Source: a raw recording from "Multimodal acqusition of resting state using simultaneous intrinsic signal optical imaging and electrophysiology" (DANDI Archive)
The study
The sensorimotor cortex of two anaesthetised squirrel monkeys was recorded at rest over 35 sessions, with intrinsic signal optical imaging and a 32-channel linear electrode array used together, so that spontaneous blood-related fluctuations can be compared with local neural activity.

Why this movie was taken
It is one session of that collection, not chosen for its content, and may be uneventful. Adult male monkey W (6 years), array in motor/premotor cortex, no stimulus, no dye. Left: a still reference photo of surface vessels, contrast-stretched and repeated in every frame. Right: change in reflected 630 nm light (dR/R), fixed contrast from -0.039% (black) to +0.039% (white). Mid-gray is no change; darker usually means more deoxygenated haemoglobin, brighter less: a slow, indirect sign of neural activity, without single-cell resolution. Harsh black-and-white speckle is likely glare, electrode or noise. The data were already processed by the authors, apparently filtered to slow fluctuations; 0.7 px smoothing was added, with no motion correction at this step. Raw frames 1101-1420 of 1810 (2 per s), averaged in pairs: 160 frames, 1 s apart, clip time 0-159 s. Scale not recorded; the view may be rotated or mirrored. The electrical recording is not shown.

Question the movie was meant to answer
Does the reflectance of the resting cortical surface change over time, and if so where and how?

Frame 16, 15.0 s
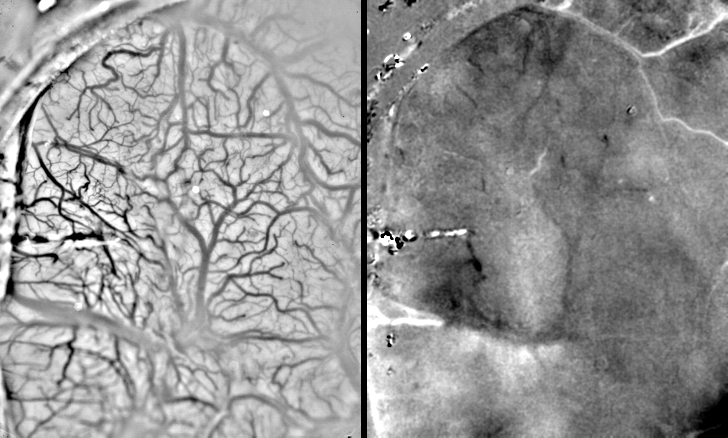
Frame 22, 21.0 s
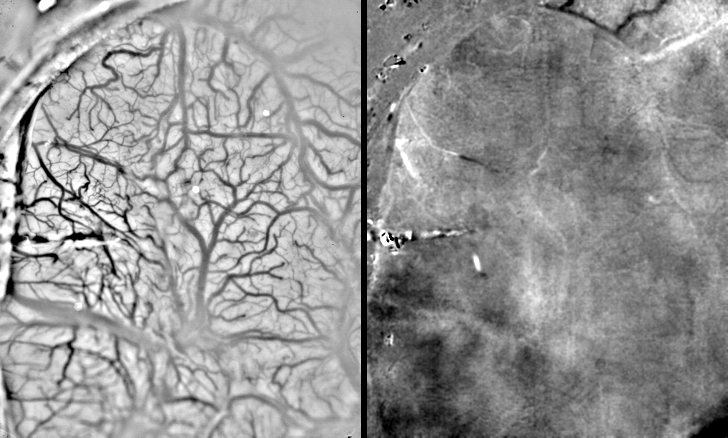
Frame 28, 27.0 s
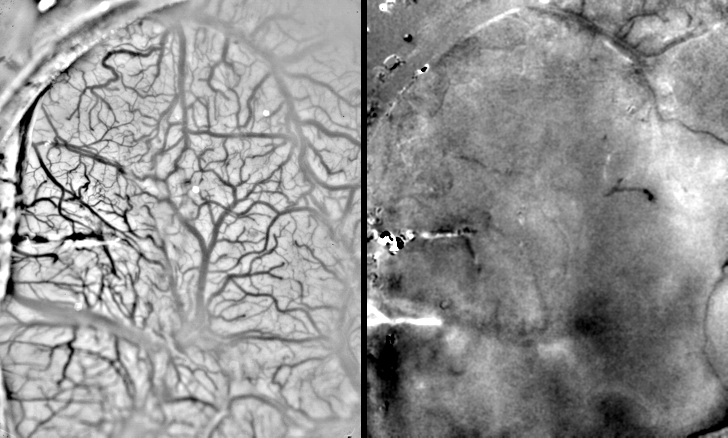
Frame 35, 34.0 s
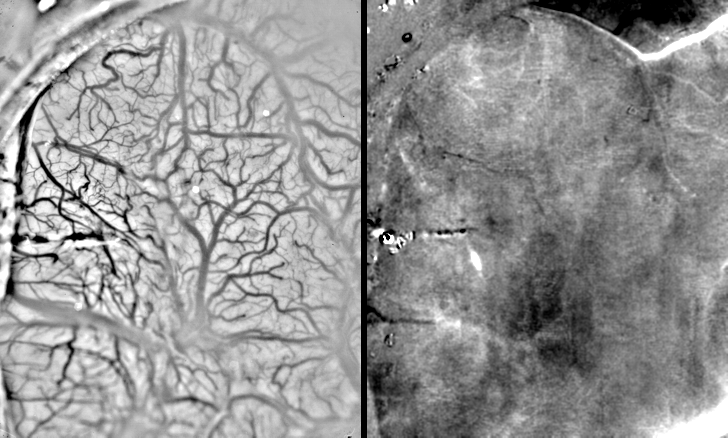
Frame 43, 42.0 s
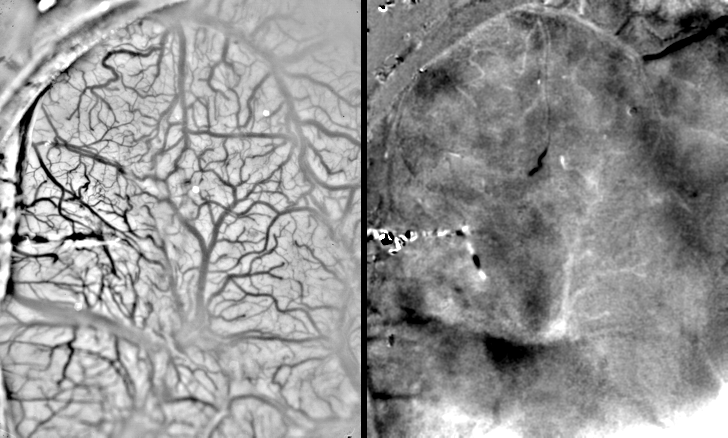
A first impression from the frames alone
A vessel whose signal always stops at the same point, often with tissue of opposite sign just beyond: candidate diving arteriole and its supply field. Seen: the slender vessel switches sign many times, and its signal ends abruptly at nearly the same point. When it is dark (109-113 s, more weakly 34-36 s), a lighter patch begins at that end. When it is bright (77-81, 92-95, 145-149 s), a dark focus or band begins there. Exceptions are 31 s (bright end) and 131-134 s (dark with dark tissue nearby). Established: dilation adds absorbing blood to a pial artery, and extra inflow lowers deoxyhaemoglobin in the tissue it feeds. Inference: this may be an arteriole diving into cortex, with its calibre and downstream oxygenation visible in one unlabelled 630 nm movie. The notes treat the vessel and its neighbouring patches mostly separately.

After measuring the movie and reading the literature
Vessel's slow signal stops at a vessel junction
In one resting monkey brain, the slow brightness swings of a thin surface vessel always stop at the same point, where the still photo shows it meeting a darker branch, while the opposite-coloured tissue beyond (7 of 12 episodes) belongs to a broad area whose sign is partly set by how the data were processed, so a feeding relation is not shown.

The tests that would settle the claim (vessel type, diameter, flow direction) cannot be run on this movie, and no other opened movie contains the vessel (0 of 5). What follows concerns one vessel and about seven slow cycles.

At the array-side margin a thin forked surface vessel swings between dark and bright, with a main peak at 0.044 Hz. The first reader saw that its signal always stops at one point, often with opposite-coloured tissue beyond, and proposed an arteriole diving into cortex with its supply field.

The stop is real. It lies at x = 76 with SD 1.7 px in 111 frames of either sign. After correcting a 2-3 px offset between photo and movie, the active stretch covers a continuous dark vessel up to the corner where a darker branch joins it beside the large crossing vessel. The vessel does not visibly vanish; its signal does, and the branch carries almost none. Why the branch is silent is not explained.

The opposite tissue is weaker. It appears in 7 of 12 strong episodes, with 3 of the same sign and 2 near zero. Zero-lag correlation is -0.34 (p = 0.09 one-sided, 0.17 two-sided) and falls to -0.08 when surrounding tissue is regressed out. The best lagged value, -0.59, has the patch leading by 4 s (p = 0.011), the wrong order for dilation feeding it; 5.7% of field patches do as well. Rings do not peak at the end. A broad area near the array is more strongly opposite (r0 = -0.62, p = 0.001).

Processing matters. The frame mean is almost constant in 6 of 6 movies, below all 500 surrogates in each, so a common signal was probably removed. That pushes areas into opposite signs, and sign is only relative. Slow filtering and 1 s averaging also leave few independent cycles and hide sub-second order. Neither creates a sharp end at a vessel junction. Motion does not explain the signal (1.3% of variance, p = 0.15; injected motion 56%).

The margin end of the vessel leads the stop, in 11 of 12 zero crossings. This suits transport or propagation, and does not separate artery from vein.

My reading is a junction between compartments in different haemodynamic phases. Venous identity and dilution are inference; the opposite sign in the crossing vessel speaks against simple dilution. A masked artery is a fair rival. The nearest paper opened, PMC6099526, reports localised slow oscillations with phase gradients in human cortex. Only the single fixed-stop example is left as new. No source paper was found.

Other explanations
1. Diving arteriole plus supply field (about 8%). For: abrupt fixed end; signal moves towards it with a 1-3 s delay. Against: the patch leads by 4 s; no peak at the end in rings; local relation is -0.08 once surrounding tissue is removed; the photo shows a joining dark branch. Decisive tests, green light or speckle for vessel type and diameter imaging, cannot be run.
2. Artery passing under or beside the large vessel, its signal masked (about 20%). For: the end touches the large vessel's lower edge. Against: a branch is visible just below the junction. Not tested.
3. Opposite sign from common-signal removal plus chance phase (likely a large contributor to the sign part, cannot explain the fixed stop). For; zero-lag p 0.09-0.17. Against: within-field mean regression leaves -0.26 (patch) and -0.60 (crossing vessel), but the removed signal cannot be recovered.
4. Motion or edge artefact (under 5%). With the photo offset corrected, photo gradients explain 1.3% of variance around the vessel (p = 0.15 against shifted gradients) and 2.0% at the end (p = 0.41); an injected shift of equal variance gives 56%. The earlier uncorrected test gave 2.8% against a 95th percentile of 2.7%, marginal.

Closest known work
Nearest: PMC6099526 (passages opened). Human cortex, slow sinusoidal haemodynamic oscillations in localised regions with distinct frequencies and continuous phase variation; small vessels take part in one oscillation; wavefronts about 1 mm/s. Same: slow vascular oscillation, neighbouring areas in different phases, progressive delay. Differs: human, multi-wavelength, about 0.1 Hz. Left as new here: only one example of a signal with a fixed stop at a pial junction, not seen in the passages read.
PMC11931294 (passages opened): mouse artery, vein, parenchyma and draining vein have different time courses; locomotion-evoked, awake, HbT measured.
PMC7657412 (passages opened): 0.03-0.3 Hz haemodynamics distinguish vessels, cortex and bleeding; a segmentation method.
PMC12159494 (opening only): haemodynamic travelling waves in inflamed rat cortex.
PMC7481125 (opening only): stimulus-evoked retrograde dilation of mouse pial arteries.

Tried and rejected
Motion as main cause: rejected with a positive control. Sign inversion or delay from clipping: r = -0.29 in unclipped frames, delay survives in zero crossings. Common-signal removal as a cause of the opposite sign: my first draft rejected it on the basis of; a check reverses that, and it now stands as a contributor. Same vessel elsewhere: out of field (a check returned nothing). Vessel peaks give mixed patch signs at zero lag: dark peaks at 40, 68, 115, 139 s give +2, +17, +80, +23; bright peaks at 16, 29, 79, 98, 123, 147 s give -16, +12, -40, -39, +16, -42. A check failed on import and was rerun as a check. The ridge controls sample vessel points, not true vessel ends, so the control the first reader asked for is only partly met.

